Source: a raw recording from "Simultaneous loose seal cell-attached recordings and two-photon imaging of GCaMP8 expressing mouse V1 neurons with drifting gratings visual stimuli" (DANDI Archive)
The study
The authors test how quickly and sensitively green calcium sensors (jGCaMP8s/m/f, jGCaMP7f, XCaMP-Gf) report action potentials, by imaging layer 2/3 of mouse primary visual cortex while recording one neuron electrically with a loose-seal pipette.

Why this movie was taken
It is one recording of many in that sensor comparison, not chosen for what it shows. Lightly anaesthetised male mouse, AAV-expressed jGCaMP8s (brighter when calcium rises) in cell bodies and neuropil, logged depth 107 µm. Top panel: fluorescence, fixed contrast. Bottom panel: dF/F of the same field against each pixel's 25th percentile in the clip, -20% (black) to +146.6% (white), more smoothed. The recorded pyramidal neuron is about 50% from the left and 57% from the top of each panel. Pixels 0.42 µm. Two-photon imaging at 120 Hz, 30 raw frames averaged per frame (about 0.25 s), so fast kinetics are blurred; 59.69 s excerpt, motion-corrected by the authors, bleaching uncorrected. Full-field gratings (1 Hz) drift for about 2 s, starting at 1.7 s (0°), 5.7 (45°), 9.8 (270°), 13.9 (135°), 17.9 (180°), 22.0 (90°), 26.1 (0°), 30.1 (180°), 34.2 (225°), 38.2 (270°), 42.3 (315°), 46.4 (225°), 50.4 (90°), 54.5 (45°) and 58.6 s (225°).

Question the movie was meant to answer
Does fluorescence change in the recorded neuron, other cell bodies or neuropil, when, and how does any change relate to the gratings and to the neuron's spikes?

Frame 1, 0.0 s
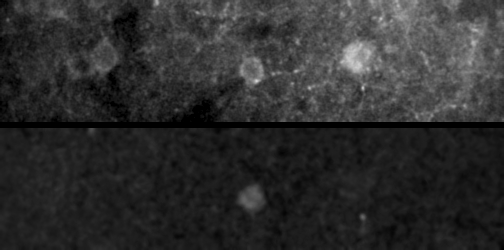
This is a patch of layer 2/3 in mouse visual cortex, where pyramidal cell bodies sit in a mesh of dendrites and axons. When a neuron fires, voltage-gated channels admit calcium. The calcium binds the calmodulin part of jGCaMP8s and brightens it, so fluorescence follows spiking with a lag and outlasts it. Many neurons here prefer particular edge orientations or directions, and the gratings will test whether the recorded cell does. No spike trace appears in the movie, but the pipette's counts for each second accompany it.

The recorded neuron is already about 35% above its own baseline, 1.7 s before the first grating. It has therefore probably just fired spontaneously. Its sensor forms a ring around a dimmer nucleus, as expected for a mostly cytosolic indicator in a healthy cell. The brighter soma to its right shows almost no dF/F, so its brightness is high resting fluorescence rather than a current transient. Its nucleus is as bright as its cytoplasm, as in neurons that accumulate GCaMP in the nucleus during strong or long expression, which can blunt their responses [PMC9699699]. A small spot below that soma is also raised, probably a bouton or dendritic segment. Other somata and most neuropil are quiet. The dark wedge ending at the recorded cell is probably the pipette; the other dark gaps are probably vessels.

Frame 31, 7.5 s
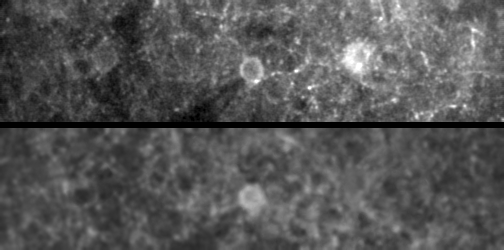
A spontaneous burst runs into the first grating (0°), and the second (45°) then drives the recorded neuron and the surrounding network together. The calcium seen at 0 s climbed to about 85% at 0.2 s and cleared by 1.2 s. At 1.5 s, before any grating, a soma left of the recorded cell reaches about 70% with its proximal dendrites, while a structure near the right edge and its long process also brighten. The recorded soma follows, at about 65% at 1.7 s and 85% at 2.0 s, against neuropil near 20-30%. The pipette counts five spikes between 1 and 2 s. This burst straddles 0° onset (1.7 s), so it is probably spontaneous, perhaps topped up by onset drive.

The soma empties by 2.7 s, and a second neuropil wave at 3.5 s leaves it dark; no spikes are counted from 2 to 6 s. The local axons and dendrites are thus active while this cell is silent.

During 45° (5.7 s), a somatic ring appears at 6.5 s and holds 80-95% from 6.7 to 7.5 s, against neuropil near 20-35%. Neuropil contamination alone cannot explain this, and seven spikes are counted between 6 and 7 s. A far-left soma joins weakly around 6.7-7.0 s. The bright neighbouring soma gains fluorescence in both gratings, but hardly beyond the neuropil, so its own spiking is uncertain.

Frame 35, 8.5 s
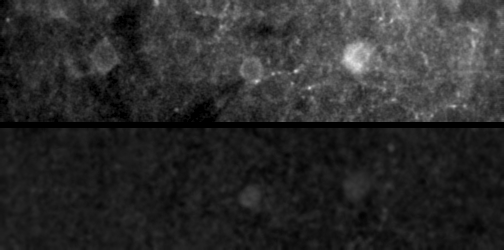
The recorded neuron's calcium peaks as the 45° grating ends, then its pumps and exchangers clear the load. Its soma climbs to about 110-130% dF/F at 7.7 s, so it was probably still firing late in the stimulus. It then falls to roughly 80, 45 and 20% at successive quarter-second steps, with no rebound to suggest a substantial new burst.

The neuropil empties sooner, from about 30% at 7.7 s to near baseline by 8.2 s and slightly below it by 8.5 s. Thin axons and dendrites, with more membrane per volume, probably clear calcium faster; the soma also started higher.

A faint soma touching the recorded cell's lower right, and a process above it, also brighten at 7.7 s and fade by 8.2 s, so the response was shared. The bright neighbouring soma now outlasts the neuropil at perhaps 15%, which favours a small signal of its own, slowed perhaps by calcium buffering from abundant sensor. The diamond-shaped soma farther left looks clearer only because its surroundings dimmed.

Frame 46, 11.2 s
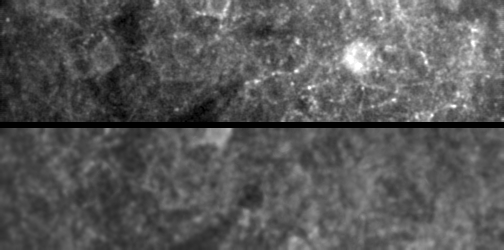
Between gratings, the network fires without a stimulus, and the 270° grating then recruits a different set of cells. By 9.0 s, over a second after the 45° grating ended, the recorded soma jumps to about 105% dF/F, and the pipette counts four spikes between 8 and 9 s. The neuropil, the soma touching its lower right, a spot and a long process, probably a dendrite of unknown parentage, also brighten. This is probably a spontaneous population burst; spontaneous activity becomes more correlated in anaesthetised mouse V1 [PMC4338011], though a late off-response is possible. The soma falls to roughly 30% by 9.5 s and is near baseline by 10.0 s. Because this event rivals the 45° response, that response needs repeats before it counts as tuning.

After 270° onset (9.8 s), neuropil climbs to about 40% by 11.2 s. Somata at the field's upper and lower edges rise together from 10.5 s. The upper reaches about 95% at 10.7 s and is still raised at 11.2 s; the lower holds near 70-80%. The recorded soma stays darker than its surroundings, and the pipette counts no spikes from 9 to 12 s, so the cell is silent despite active local input. Calcium cannot show whether it is inhibited or simply undriven.

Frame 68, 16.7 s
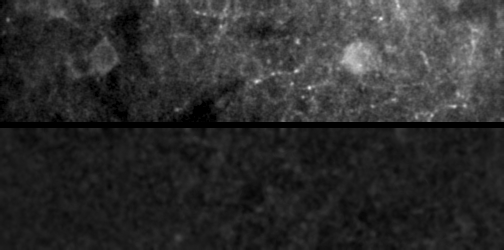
The recorded neuron stays quiet through the 270° grating, then fires its strongest burst just before the next one. Neuropil peaks near 50% at 11.7 s and is still about 35% up at 12.2 s, roughly 0.4 s after that grating ended, while the soma remains dark and the upper-edge soma has faded. By 13.0 s the neuropil has largely emptied, yet the recorded cell shows a ring of about 25%, its nucleus excluded; the pipette counts two spikes in the preceding second.

At 13.5 s, 0.4 s before 135° onset, its soma leaps to about 115%, and at 13.7 s it reaches the display ceiling with a dendrite brightening above it. Thirteen spikes are counted between 13 and 14 s. A far-left soma fires with it, near 95% at 13.5 s, and a process above and to the right also lights up. The burst starts before the grating, so it is spontaneous and involves several cells.

The grating begins (13.9 s) while this calcium is clearing, from about 125% at 14.0 s to 70% at 14.5 s, 35% at 15.0 s and near baseline at 15.7 s. This is slower than after smaller bursts, in keeping with a larger load, and no spikes are counted from 14 to 17 s. The 135° grating therefore evokes no firing here, and neuropil rises only to about 25%. The field is quiet at 16.7 s.

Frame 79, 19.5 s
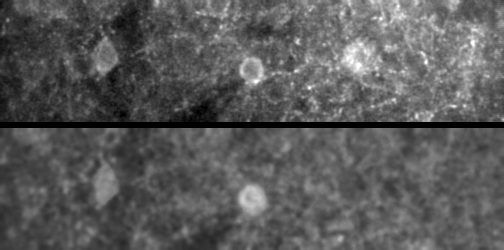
Two episodes overlap here: a spontaneous burst begins before the 180° grating (17.9 s), and the grating then engages the recorded neuron and the network more durably. The recorded soma fires first, reaching about 45% at 17.5 s, with four spikes counted between 17 and 18 s. By 17.7 s the diamond-shaped neuron has clearly fired, at about 75% dF/F around a darker nucleus. It passes the display ceiling at 18.2 s and its nucleus has filled, perhaps as calcium spread inward, although out-of-focus cytoplasm could contribute. Its proximal dendrite also brightens. A lower-right process is active around 17.7-18.2 s. The upper-edge soma rises by 18.0 s, peaks near the ceiling at 18.2 s and fades towards the neuropil by 19.5 s, while the diamond cell drops to about 70%.

The recorded soma reaches about 50% at 18.0 s and 90% by 18.2-18.5 s, dips to 70% at 18.7 s, then returns to 95-100% until 19.5 s, as neuropil climbs to 35-40%. Eight spikes are counted between 18 and 19 s and three in the next second, so the raised calcium reflects repeated firing rather than one slow decay. The response outlasts the brief burst at 0° onset, but because spontaneous firing began before the grating, direction preference needs repeats.

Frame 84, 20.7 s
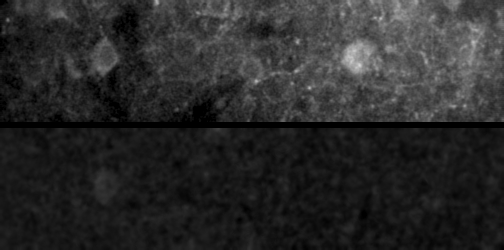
The recorded neuron stops strong firing before the 180° grating ends, and the network then empties to baseline. Its soma falls from about 100% at 19.5 s to roughly 65% at 19.7 s and 40% at 20.0 s, while the neuropil still holds near 35% at 19.7 s; neuropil drops mainly from 20.0 s, about when the stimulus ends. The pipette counts no spikes from 20 to 22 s. The cell's drive therefore probably lapsed first, perhaps through adaptation, inhibition or the 1 Hz grating phase, while other local axons and dendrites stayed active. By 20.5 s the soma is indistinguishable from its surroundings.

The diamond-shaped neuron declines more slowly: it starts lower, near 70%, yet keeps about 20% at 20.2 s and 10% at 20.7 s. Its residue is rounded and central, consistent with slow calcium clearance from the nucleus, although stronger buffering or occasional spikes are also possible. The bright neighbouring soma dims with the neuropil and does not outlast it, which weakens the earlier suggestion that it carries its own slowly clearing signal.

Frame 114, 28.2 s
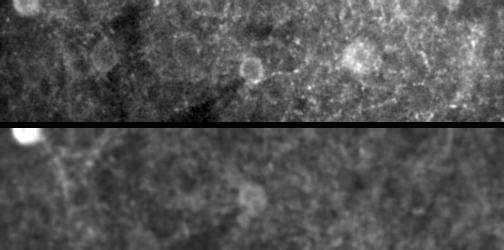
The recorded neuron again sits out a grating that engages the network, then fires twice in the gap and strongly at the start of the next. During 90° (22.0 s), neuropil rises to about 20% by 22.7-23.0 s, then empties by 23.7 s, while the soma stays darker; one spike is counted. With neuropil empty, the soma shows a cytoplasmic ring near 20% at 24.5 s and again at 25.7 s, falling to its floor between. These are two brief transients, and the pipette counts two spikes in each of those seconds, so even a pair of spikes is visible against quiet neuropil.

Within about a quarter-second of 0° onset (26.1 s) the soma jumps to about 90%, ahead of the neuropil. It peaks near 115% at 26.5 s, with ten spikes counted between 26 and 27 s, and clears to about 15% by 27.7 s. This repeats the brief burst at the first 0° onset, so the cell is not silent at 0°, although raised excitability beforehand makes visual and spontaneous drive hard to separate.

Neuropil reaches about 25% at 26.7-27.0 s and empties, then a second wave lifts it to 30% at 28.2 s, with the soma back to about 65%. A neuron at the far-left upper edge, which flickered around 26 s, exceeds the display ceiling at 28.2 s, with nearby processes, probably dendrites, brightening. The diamond neuron shows no distinct response, and the bright neighbour stays below neuropil in dF/F.

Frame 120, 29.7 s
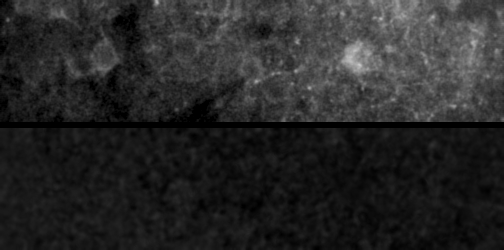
The network makes one last burst just after the 0° grating, then falls silent, and the recorded neuron drops out first. Its soma, near 60% at 28.2 s, merges with its surroundings by 28.5 s even as neuropil rises to about 35-40%. It has therefore probably stopped firing strongly while local axons and dendrites remain active, as at the end of 180°.

A far-left neuron, inconspicuous at 28.2 s, reaches about 100% at 28.5 s as a ring around a darker nucleus. It was recruited roughly 0.3 s after the grating ended, so this could be an off-response, a delayed visual response or spontaneous spiking. It falls to about 70% at 28.7 s and nearly to baseline by 29.0 s. The upper-left neuron clears more slowly, leaving a faint residue at 29.2 s, in keeping with its larger load.

Neuropil empties mainly between 28.7 and 29.0 s. A thin vertical process and short segments below the diamond neuron stand out around 29.2 s, perhaps from isolated dendritic or axonal activity, though a slight focal shift is possible. By 29.7 s the field is quiet, just before 180° repeats.

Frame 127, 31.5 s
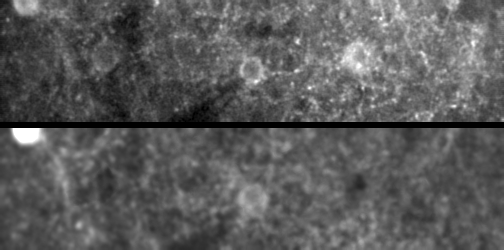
The second 180° grating (30.1 s) recruits the local network in stages, starting with one neuron. The upper-left cell, quiet at 30.2 s, brightens to about 100% dF/F at 30.5-30.7 s as a ring around its nucleus, with a thin process below it, probably its dendrite, also brightening. It sags by 31.0 s, then recovers and exceeds the display ceiling by 31.5 s. This suggests two spike bursts, their peaks about 0.75 s apart, perhaps related to the grating phase. Having also fired strongly as the 0° grating ended, it may prefer this orientation in either direction.

The recorded soma is darker than neuropil from 30.5 to 31.0 s, then reaches about 70% at 31.5 s as neuropil climbs to about 40%. The pipette counts no spikes between 30 and 31 s and seven in the next second, so the delay is in its firing and not only in calcium. Firing again at 180° supports visual drive. Its timing differs from the first trial, where firing began before the grating, so local state or inhibition probably gates it.

The diamond neuron stays below its surroundings, so its earlier firing around 180° was more likely spontaneous than tuned.

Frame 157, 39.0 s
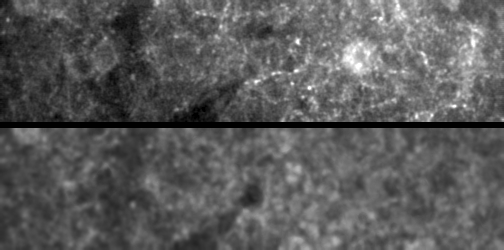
The recorded neuron fires between gratings and to 225°, but stays out of 270° again, while its neighbours follow their own schedules. It peaks near 90% at 32.2 s as 180° ends. At 32.7 s it has sunk to the neuropil, while the soma touching its lower right shows a ring near 60%, so that cell has probably spiked itself, spontaneously or as an off-response. At 33.0-33.5 s, with no grating on, the soma beside the diamond neuron fires strongly, its ring and dendrites standing out, and the recorded soma reaches about 65% at 33.2 s with three spikes counted between 33 and 34 s. A sparse spontaneous burst has thus involved both.

Neuropil is already up about 35% just before 225° begins (34.2 s), and the recorded soma does not exceed it until 35.2 s. It then holds about 120% to 35.7 s against neuropil near 45%, with seven spikes counted between 35 and 36 s. Somata at the upper and lower edges join at 35.7 s. The soma has almost cleared by 36.7 s, and after a small neuropil rise the field is quiet at 37.7 s.

At 39.0 s, 0.8 s into 270°, neuropil climbs to about 40% but the soma stays near baseline. The cell has answered 0°, 45°, 180° and 225° and failed at 270° twice and 90° once, which suggests broad tuning that avoids the 90°/270° orientation. A small cluster above and to its right, probably boutons or dendrites, also brightens.

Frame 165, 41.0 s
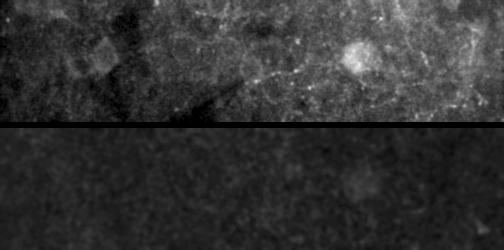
The 270° grating again drives the local network without strongly recruiting the recorded neuron. Its soma stays darker than the surrounding neuropil until the stimulus ends at about 40.2 s, then blends into it as the neuropil empties. The pipette counts only one spike between 39 and 40 s and two in the next second, too few to stand out against active neuropil.

The neuropil falls from about 40% at 39.0 s to 15% at 39.5 s, then rebounds to 25-30% and holds there until 40.5 s before clearing to baseline by 41.0 s. Input therefore arrives in two waves, perhaps following the grating cycle. A soma at the lower edge brightens sharply to about 105% at 39.2 s and declines to roughly 50% by 40.0 s, a brief burst. A structure at the lower right, with a thin process leading up from it, probably a dendrite, brightens at 40.2 s.

The bright neighbouring soma now outlasts the neuropil, at roughly 15% at 41.0 s, and its nucleus clears later than its cytoplasm. This partly revives the idea of a small, slowly clearing signal of its own.

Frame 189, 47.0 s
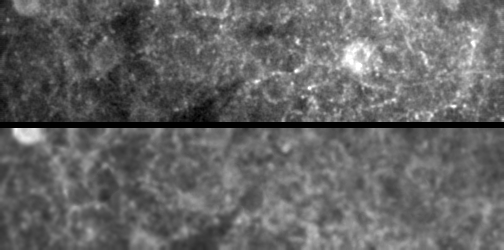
The recorded neuron fires before the 315° grating, then together with the cell touching its lower right late in it, showing that strong local spiking can occur while surrounding neuropil activity is weak. At 41.5 s, 0.8 s before onset (42.3 s), the recorded soma alone jumps to about 65% with the neuropil at baseline, and four spikes are counted between 41 and 42 s. It has decayed to about 15% by 42.0 s. Soon after onset, at 42.7 s, it fires again, near 45%. By 43.0 s it barely exceeds the neuropil, while its neighbour is near 40%. At 44.0 s they reach about 95% and 70% against neuropil near 20%, with six spikes counted from the recorded cell between 43 and 44 s. A process reaching the recorded soma, probably its dendrite, and a branched process of unknown origin also brighten, perhaps through back-propagating spikes. The recorded cell has cleared by 45.0 s and its neighbour by about 45.5 s; the field is silent at 46.0 s.

At 47.0 s, 0.6 s into 225°, neuropil jumps to about 50%, a strong synchronous recruitment. The upper-left neuron is near the ceiling, so my idea that it prefers the 0°/180° orientation looks too narrow. The recorded soma remains darker than the neuropil; its earlier 225° response was seen 1 s after onset, so a failure cannot yet be called.

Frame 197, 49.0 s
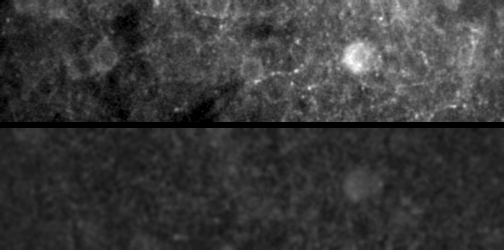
The recorded neuron stays out of most of the 225° grating and then fires in its last moments, so the 47.0 s absence was a delay rather than a failure. Its soma remains darker than strongly active neuropil through 48.0 s, then becomes a ring near 85-90% at 48.2 s, 1.8 s after onset. The pipette counts no spikes between 47 and 48 s and six in the next second, confirming a late burst. A top-edge soma and a process above the recorded cell brighten with it. This second response to 225° supports visual drive at the 45°/225° orientation, but its lateness suggests that inhibition or network state helps set the timing.

The upper-left neuron fades from its 47.0 s peak into the background by 47.7 s, then fires again by 48.0 s. The spacing is one second here and was about 0.75 s at 180°, so locking to the 1 Hz grating cycle is possible but not shown.

Neuropil peaks near 60% around 48.0 s, and the network empties after the grating ends, nearly to baseline by 49.0 s. The bright neighbour again outlasts it, at roughly 25-30% and including its nucleus, strengthening the case for its own slowly clearing calcium.

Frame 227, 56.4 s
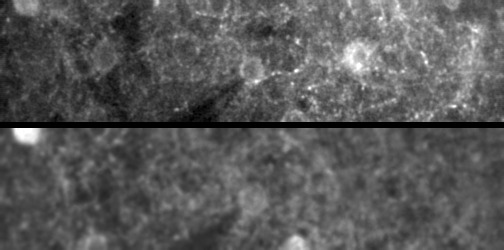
The recorded neuron fires spontaneously just before one grating, sits out that grating, then answers the next. At 50.0 s the soma beside the diamond neuron reaches about 80%, and the far-right structure and its long process, active together at 1.5 s, light up again. At 50.2 s, 0.2 s before 90° onset, the recorded soma follows as a ring near 75-80% with short stubs, probably proximal dendrites, while neuropil is nearly silent. Several thin processes are also active, so this is a sparse burst in scattered cells. During 90°, neuropil reaches 30-40% from 51.4 s, yet the recorded soma stays darker than its surroundings, as in the first 90° trial, with one spike counted between 51 and 52 s and none in the next second. The upper-left neuron does fire, near 85% at 51.7 s.

After a quiet field at 53.9 s, 45° (54.5 s) brings the soma to about 65% at 55.2 s and a peak near 100% at 55.7 s, falling to 60% at 56.2-56.4 s, against neuropil near 35-40%. Six spikes are counted between 55 and 56 s. This repeat is comparable to the first during its first 1.5 s and strengthens the case for visual drive at the 45°/225° orientation. The upper-left neuron exceeds the ceiling from 56.0 s, adding 45° to its broad responses, and two lower-edge somata also brighten.

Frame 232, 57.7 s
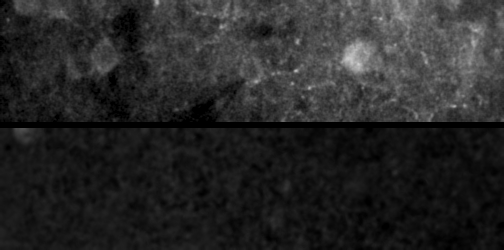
The recorded neuron adds a second burst as the 45° grating ends, and the local network then shuts down within about half a second. Its soma rises from about 55% at 56.4 s to roughly 80-90% at 56.7 s while neuropil changes little, near 40%, so the cell has probably fired again. The cell touching its lower right brightens with it, to about 70%. Both also brightened near the end of the first 45° trial, so this timing supports visual drive and suggests shared input, although an off-response or spontaneous burst could still contribute.

Neuropil has fallen to about 10% by 56.9 s. Both cells drop to roughly 30% then and are near baseline by 57.4 s. Of the two lower-edge somata, the left fades by 56.7 s and the right by 57.2 s. The upper-left neuron, with the largest load, clears last: about 110% at 56.9 s, 65% at 57.2 s and 15% at 57.7 s. The bright neighbour does not clearly outlast the neuropil in dF/F, leaving its own activity unresolved.

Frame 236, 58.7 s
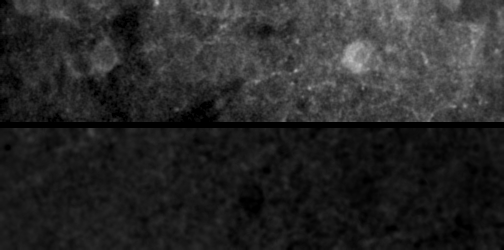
The local network rests between the 45° grating and the third 225° grating. Neuropil stays at or slightly below baseline throughout, so few axons or dendrites are firing together. Its fluorescence is no lower than in the quiet spells near 5.5 and 25 s, so this is network silence rather than bleaching. The upper-left neuron finishes clearing, from a residue of about 15% at 57.7 s to almost nothing by 58.4 s, and no soma fires strongly in the gap. The pipette counts no spikes from 57 to 59 s. Spontaneous bursts are thus intermittent rather than a fixed follow-up to each grating.

At 58.7 s, about 0.1 s after 225° onset, no clear response has begun in the recorded cell, as expected from cortical latency and sensor rise time. Its soma sits near -15%, slightly below its surroundings. It reached this same floor in earlier silent spells; because the cell fires so often, its dF/F baseline includes some residual calcium. Its ring and dimmer nucleus keep their usual ratio, so this is the resting cell. The bright neighbour's cytoplasm rises slightly while its nucleus does not, perhaps the first sign of the new response. Both earlier 225° responses came 1 s or more after onset, so this quiet start says nothing against that preference.

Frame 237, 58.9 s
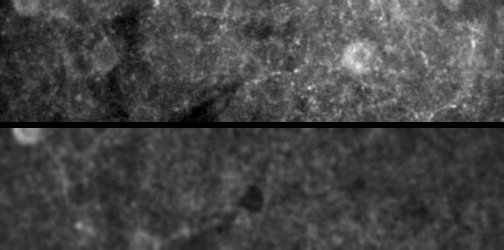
The third 225° grating now engages the network, about 0.3 s after onset, while the recorded neuron stays out of the first wave. Neuropil rises across the field within one quarter-second step, from slightly below baseline to roughly 20% dF/F. Many axons and dendrites have therefore become active together, at a delay that fits visual drive. The upper-left neuron goes from near nothing to about 90%, as a ring around its darker nucleus, so it has probably fired a burst. It was also strongly active early in the second 225° trial. A lower-edge soma and a small spot to its left join more weakly, near 45-50%.

The recorded soma remains near baseline, a dark, soma-sized gap in active neuropil, with no sign of strong firing. Its two earlier 225° responses were also late, so this is not yet a failure. Fast inhibition or slowly building excitation could explain the delay, but calcium cannot separate them. The bright neighbour again shows no excess over neuropil.

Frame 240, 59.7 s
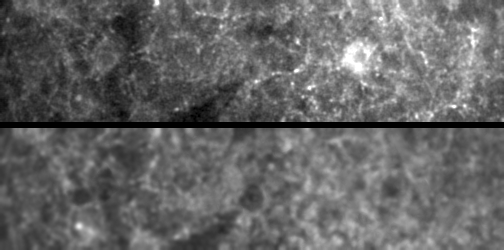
The 225° grating keeps recruiting local axons and dendrites while individual cells fire only briefly, and the recorded neuron stays out until the clip ends. Neuropil climbs from about 20% at 58.9 s to 40-50% at 59.7 s, so network activity is still building 1.1 s into the stimulus. The upper-left neuron holds near 90% until 59.2 s, then sinks into the neuropil by 59.4 s, as after a short onset burst. A far-left soma brightens at 59.2 s and also fades. A small lower-left spot, probably a bouton or dendritic segment, rises sharply at 59.7 s.

The recorded soma gains some signal but remains below its surroundings, with a faint rim and dark interior. Contamination from active neuropil could explain that rise, though the pipette counts one spike in this last second. Its earlier 225° responses came 1-1.8 s after onset, so a late burst may be cut off. Across trials it answered 45° twice and 225° twice, but also 180°, 0° and 315°, and failed on all four 90° and 270° trials. Avoidance of the 90°/270° orientation is therefore better supported than a narrow preference for 45°/225°, and its spontaneous transients are equally large. The bright neighbour does not exceed the neuropil in dF/F in any way that marks its own spiking.

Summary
In layer 2/3, spikes open calcium channels and jGCaMP8s brightens. Pumps and exchangers then clear the calcium, here usually within about a second. Gratings repeatedly recruited local axons and dendrites: neuropil rose by 20-60% dF/F, then emptied within about a second of most gratings ending. Individual neurons fired more selectively. The recorded cell rose at 45° (6.5-7.7 and 55.0-56.7 s), 180° (18.0-19.5 and 31.2-32.2 s), 225° (35.2-35.7 and 48.2 s), late in 315° (44.0 s), and around 0° onset (1.7-2.0 and 26.2-27.0 s). It stayed dim during all four 270° and 90° trials. It also fired without a grating at 0.2, 9.0, 13.5, 17.5, 24.5, 25.7, 33.2, 41.5 and 50.2 s; the 13.5 s burst was its largest. Sparse spontaneous bursts involved other cells too: a soma left of the recorded cell at 1.5 s, the diamond-shaped neuron from 17.7 s, and the soma beside it at 33.0-33.5 and 50.0 s. The upper-left neuron fired on many later gratings.

The focal plane and resting brightness held steady, so quiet periods are real. The bright neighbour keeps a sensor-filled nucleus at rest, and its nucleus clears late, so its responses may not represent a healthy cell's. The dark wedge ending at the recorded cell is probably the pipette.

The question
Largely answered. Fluorescence clearly changes in the recorded neuron, several other somata and the neuropil. Neuropil follows most gratings (19.5, 31.5, 56.4 and 59.7 s), though weakly at 135° and 315°. The recorded soma exceeds neuropil at 19.5 and 31.5 s, so contamination alone does not explain its signal, but lies below it at 59.7 s. Repeated responses at 45°, 180° and 225°, against four failures at 90° and 270°, suggest broad orientation tuning away from the 90°/270° axis. The 0° bursts began around onset and may be partly spontaneous, 135° and 315° were shown once, and the third 225° trial is cut off.

The pipette's counts agree with the calcium. Every clear somatic rise above neuropil fell in a second with spikes, none in a silent second, and the size of the rise tracked the count (correlation 0.89), from two spikes at 24.5 s to thirteen around 13.5 s. Neuropil did not follow this cell's spikes (0.17). Counts are approximate and in one-second bins, and one to three spikes can be lost in active neuropil (39.0-41.0 s). Averaging over 0.25 s hides single-spike kinetics.

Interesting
First, the recorded neuron can fire late, after neuropil has risen (31.5 and 48.2 s), and the pipette confirms silence before each burst. Early inhibition, slowly building excitation or network state could delay it; at 0° it fired near onset. I am moderately sure of the delay, but not of its cause. Aligning spikes to grating phase, then measuring synaptic conductances by whole-cell recording, would test this.

Second, the upper-left neuron fired twice in a trial at 180° (30.7 and 31.5 s), 225° (47.0 and 48.0 s) and 45° (55.0 and from 55.7 s). Phase-sensitive simple cells modulate as a grating drifts [PMC6464514], but these spacings, about 0.75-1 s, fit the 1 Hz cycle only loosely. Confidence is low; varying temporal frequency and starting phase at full frame rate would test it.

Third, the recorded cell and the cell touching its lower right brightened together at 7.7, 9.0, 44.0 and 56.7 s, but the neighbour was active alone at 32.7 s, and over the whole clip their signals above neuropil are uncorrelated. They may share some input at times. Confidence is low, because adjacent cells can contaminate each other's signal. Noise correlations after neuropil subtraction, then paired recordings, would help.

